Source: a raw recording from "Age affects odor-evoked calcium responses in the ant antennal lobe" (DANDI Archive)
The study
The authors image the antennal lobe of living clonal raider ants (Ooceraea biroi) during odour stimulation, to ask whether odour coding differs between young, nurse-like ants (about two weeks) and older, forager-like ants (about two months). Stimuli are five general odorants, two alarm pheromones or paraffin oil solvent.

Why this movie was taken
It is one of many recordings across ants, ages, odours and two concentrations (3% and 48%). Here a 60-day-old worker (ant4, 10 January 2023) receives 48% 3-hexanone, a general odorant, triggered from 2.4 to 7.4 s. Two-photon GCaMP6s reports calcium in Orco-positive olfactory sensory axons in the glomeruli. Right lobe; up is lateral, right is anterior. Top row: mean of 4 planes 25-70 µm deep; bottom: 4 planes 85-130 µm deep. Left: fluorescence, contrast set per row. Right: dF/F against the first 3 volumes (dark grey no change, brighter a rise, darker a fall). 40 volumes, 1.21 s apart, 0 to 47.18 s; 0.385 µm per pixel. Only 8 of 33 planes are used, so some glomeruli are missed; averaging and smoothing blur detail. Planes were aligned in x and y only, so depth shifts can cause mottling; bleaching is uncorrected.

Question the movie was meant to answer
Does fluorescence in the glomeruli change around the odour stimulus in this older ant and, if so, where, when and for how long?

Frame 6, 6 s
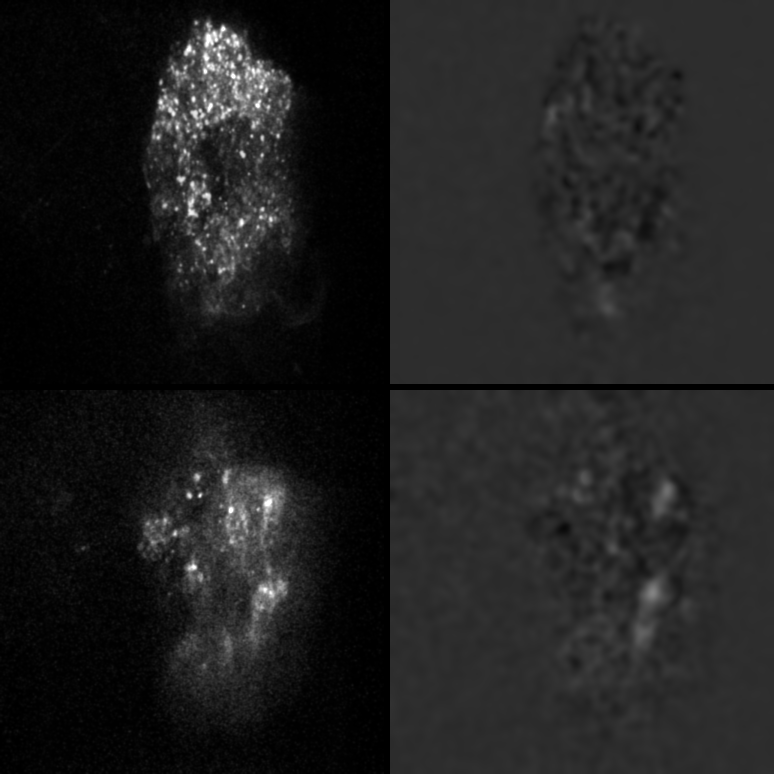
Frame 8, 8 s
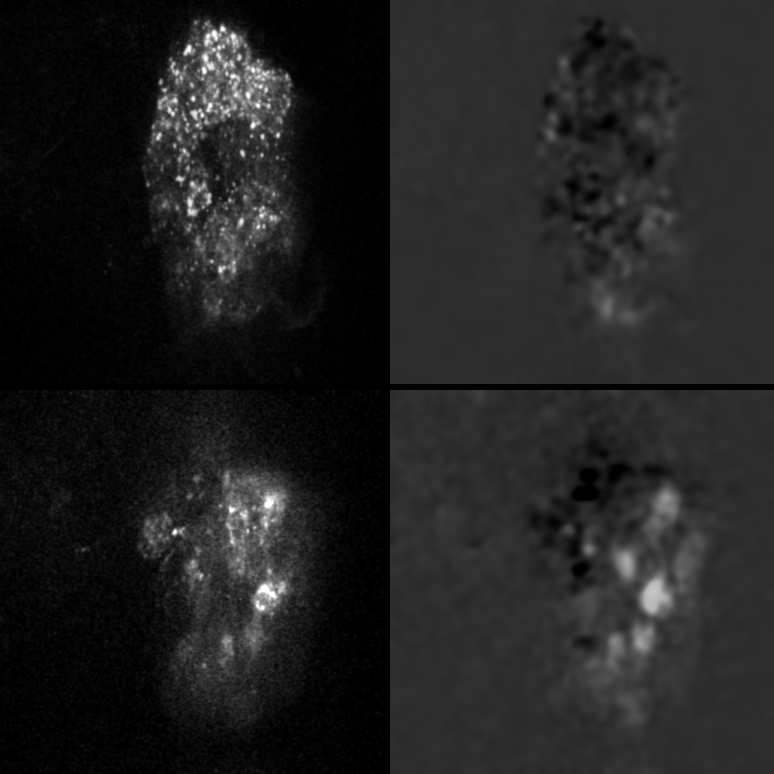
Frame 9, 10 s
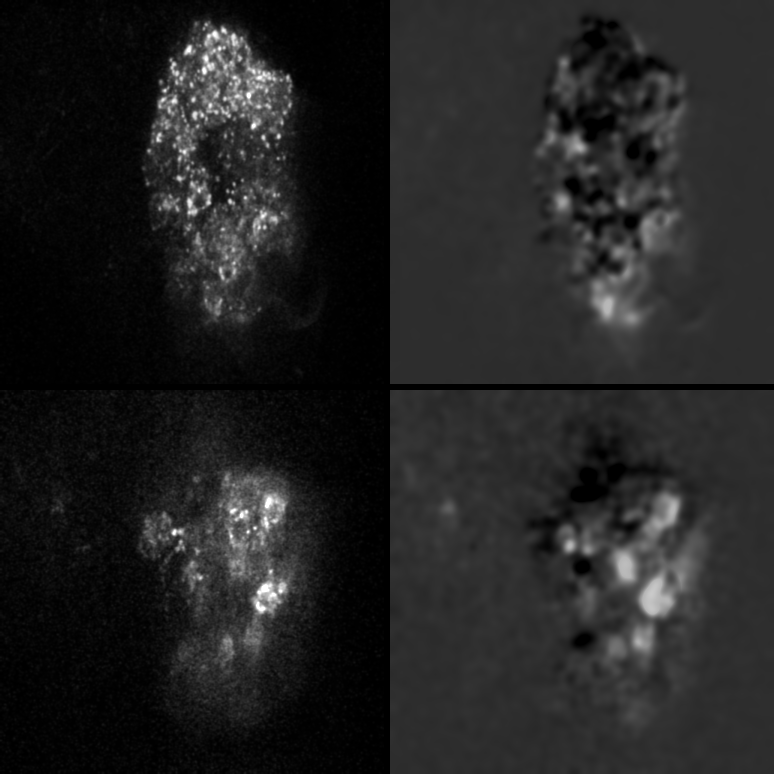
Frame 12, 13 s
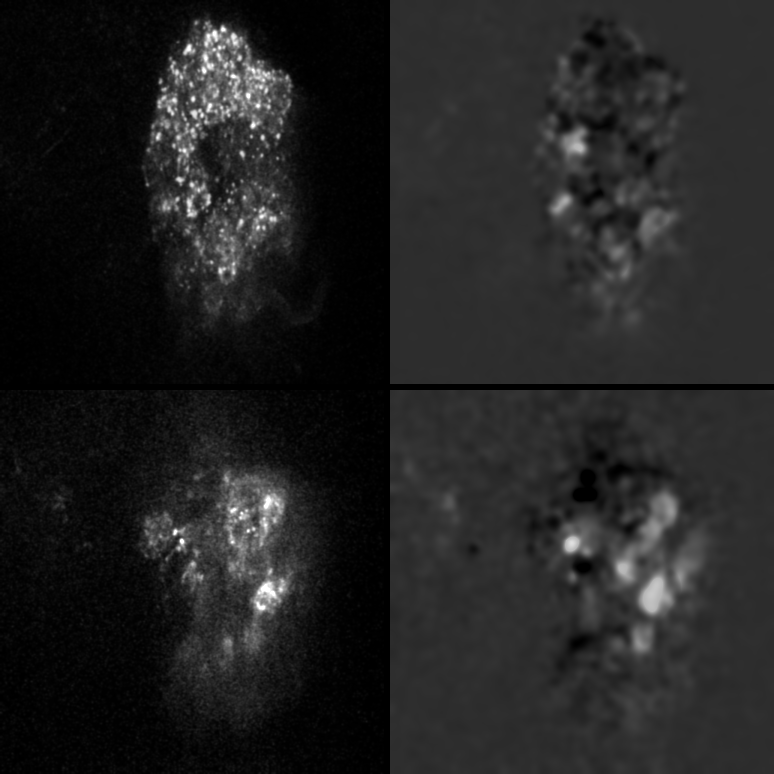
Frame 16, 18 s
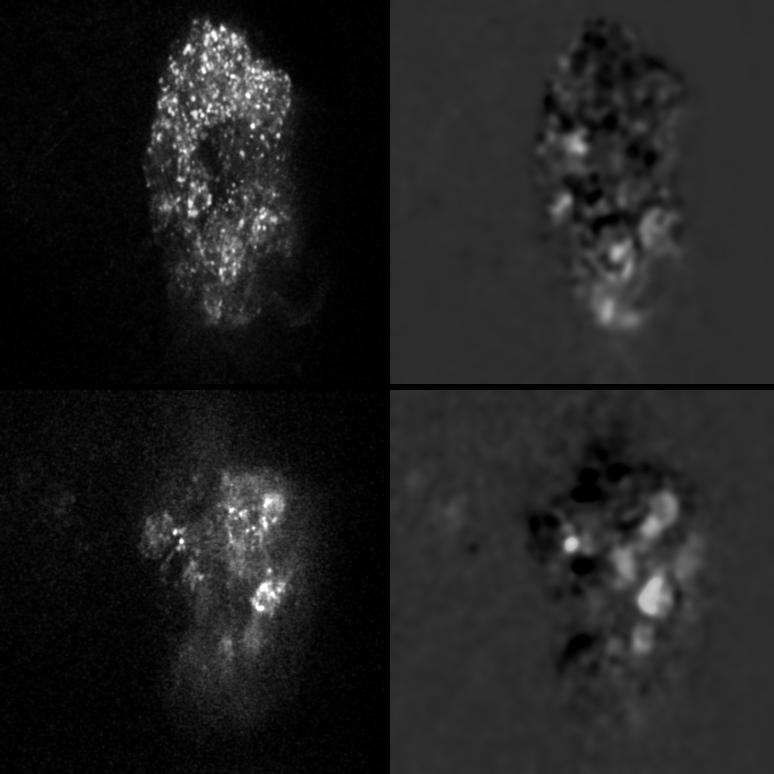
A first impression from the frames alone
One glomerular cluster holds calcium for about 40 s after a 5 s odour while its neighbours fade earlier. Seen: the main cluster rises by 6 s, peaks near 107% at 10.9 s and is still up about 33% at 47.2 s. The more lateral cluster and the medial spot are near baseline by then. The persistence also holds in the calmer volumes at 25.4 and 42.4 s. Known: all these axons carry GCaMP6s, whose decay normally takes seconds at most. Inference: persistence is specific to the site, through a receptor type that releases 3-hexanone slowly, high sensitivity to residual odour, receptor after-discharge, or slow presynaptic calcium clearance. The notes report the same ranking in a repeat trial.

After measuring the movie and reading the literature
One ant odour site fades somewhat more slowly
In one old clonal raider ant, sites in the smell centre faded over tens of seconds after a strong puff of 3-hexanone, and one site kept a larger share of its signal, but the gap is modest, the order of the other sites did not repeat in a second trial, and the cause is untested.

Olfactory axons in an ant's antennal lobe should report an odour and then recover. Here a 5 s puff of concentrated 3-hexanone left a long trace, and the first reader proposed that one deep anterior cluster holds calcium while its neighbours let go.

The evidence against a site-specific clock comes first. When the same sites are followed in this ant's second trial, the order of persistence does not repeat (rho 0.10, 12 sites), and the main ROI comes third. After allowing for fading of unresponsive tissue, one small site equals it and another comes close (0.54 and 0.46 against 0.53). In this ant's isopropanol trial, ordinary tissue drifts by up to 34%, as much as the late signal in question. The medial spot named as a neighbour is a bright point crossing focus. Tests that would identify a cause, an odour sensor, a 3% trial and registration in depth, could not be run.

What survives is a modest difference in one ant. Across the whole cluster fluorescence peaks 77% above rest at 10.9 s and is 30% up at 42.4 s and 23% at 47.2 s; its core goes from 131% to 37%. It keeps 39% of its peak, first of ten sites here, and when sites are redrawn in the repeat it is first of eighteen. In the four late volumes whose depth best matches the start, it stays above three neighbouring sites in four of four, though by less: about 44% of peak against 26-33%. Its late glow keeps the shape of the peak response.

Slow decay itself is widespread in this animal: 10 of 10 sites here and 16 of 18 in the repeat have decay constants of at least 15 s, against 17 of 24 and 7 of 21 in two other ants. Paraffin oil, in a young ant, gives no rise.

Residual odour seen longest by sensitive receptors is the simplest account, but it is inference: larger responses do not last significantly longer in any of four recordings, and unstable ranks do not favour it. Depth shift may create much of the gap. Each view averages four planes 15 um apart, so a site can mix glomeruli and change brightness when the brain moves. Motion-corrected decay fits disagreed between trials.

The source paper already reports that in old ants the 3-hexanone response of one glomerulus, PGb, declines more slowly than in young ants. Whether this cluster is PGb is unknown. Prolonged, glomerulus-specific responses are also known in fly sensory axons and in ant projection neurons. Only a within-ant comparison is added, and it is weak.

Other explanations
1. Depth shift creates most of the DIFFERENCE between A and its neighbours, not the response (about 30%, raised after the last test). For: depth changes as the response begins; ranks do not repeat across trials (rho 0.10); B and C follow depth strongly (r -0.77, -0.74); isopropanol drift reaches A's size. Against: in 4 of 4 depth-matched late volumes A stays above B, C and D; the late pattern matches the peak pattern (0.86).

2. Site-specific slow kinetics (receptor after-discharge, slow odorant release, slow presynaptic clearance), about 15%. For: A is among the longest sites in both trials, and the source paper finds slow 3-hexanone decay in one glomerulus. Against: G equals A after correction, ROI 8 exceeds ROI 1 in the matched repeat, and nothing here separates kinetics from sensitivity.

3. Saturation or bleaching alone: under 3%.

4. GCaMP6s decay alone: under 3%. In rec_16048651 14 of 21 sites have tau below 15 s with the same sensor; fits near or below baseline there are rough.

The best explanation and rivals 1 and 2 can coexist.

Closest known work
NEAREST: PMC11265976 (opened): slow decay of the 3-hexanone response in PGb of old ants. Same odour, dose, age, dataset. Differs: compared across ages in one identified glomerulus. Left as new: only a within-ant comparison of neighbouring sites, whose order does not repeat.

PMC5960692 (opened): Drosophila ORN axons with 'prolonged' responses outlasting odour and diverse dynamics; most positive glomerular responses reach baseline within the 20 s recording; odour pulses PID-checked. Differs in species, odours, sensor and shorter tails.

PMC2841603 (opened): Camponotus projection neurons, 1 s aliphatic odours including ketones; varied time courses, most with slow return over seconds, some with prolonged tonic component. Differs: second-order neurons, seconds.

PMC4994068 (opened): strong odour prolongs fly OSN peripheral responses for seconds; lingering odour versus intracellular cascades left open. Same ambiguity.

PMC6581506 (opened): PN activity outlasting the stimulus in DL1 at lowest and highest and DM6 at highest concentration. Differs: fly PNs.

PMC6038709 (search opening only): fly Na+/Ca2+ exchanger controls OSN calcium after receptor activation; a possible clearance mechanism, untested here.

PMC10334690, tried from memory as the earlier 90-day-old ant paper, is not in the open collection.

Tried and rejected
- Repeatable site ranking: rejected, rho 0.10 with aligned masks and 0.12 without alignment.
- Medial spot as a comparison glomerulus: rejected, it steps with depth and jumps with isopropanol.
- 25.4 s as a motion-free check of deep planes: rejected.
- Motion-regressed decay fits: unstable and contradictory between trials; not relied on.
- Retention predicted by peak size, onset or resting brightness: no significant correlation in 4 recordings.
- Saturation and repeated frames: rejected as explanation.
- Bright late spot near x185 y180 in the repeat: absent at peak, treated as drift.
- Averaging of the raw data: NOT rejected. Each row is a mean of 4 planes 15 um apart, so one site may mix glomeruli or be fed by out-of-focus light, and a depth shift can change its brightness. This could produce part of the gap between sites. The clip uses all 40 volumes, so time excerpting is not the cause, but it stops at 47 s before A recovers.

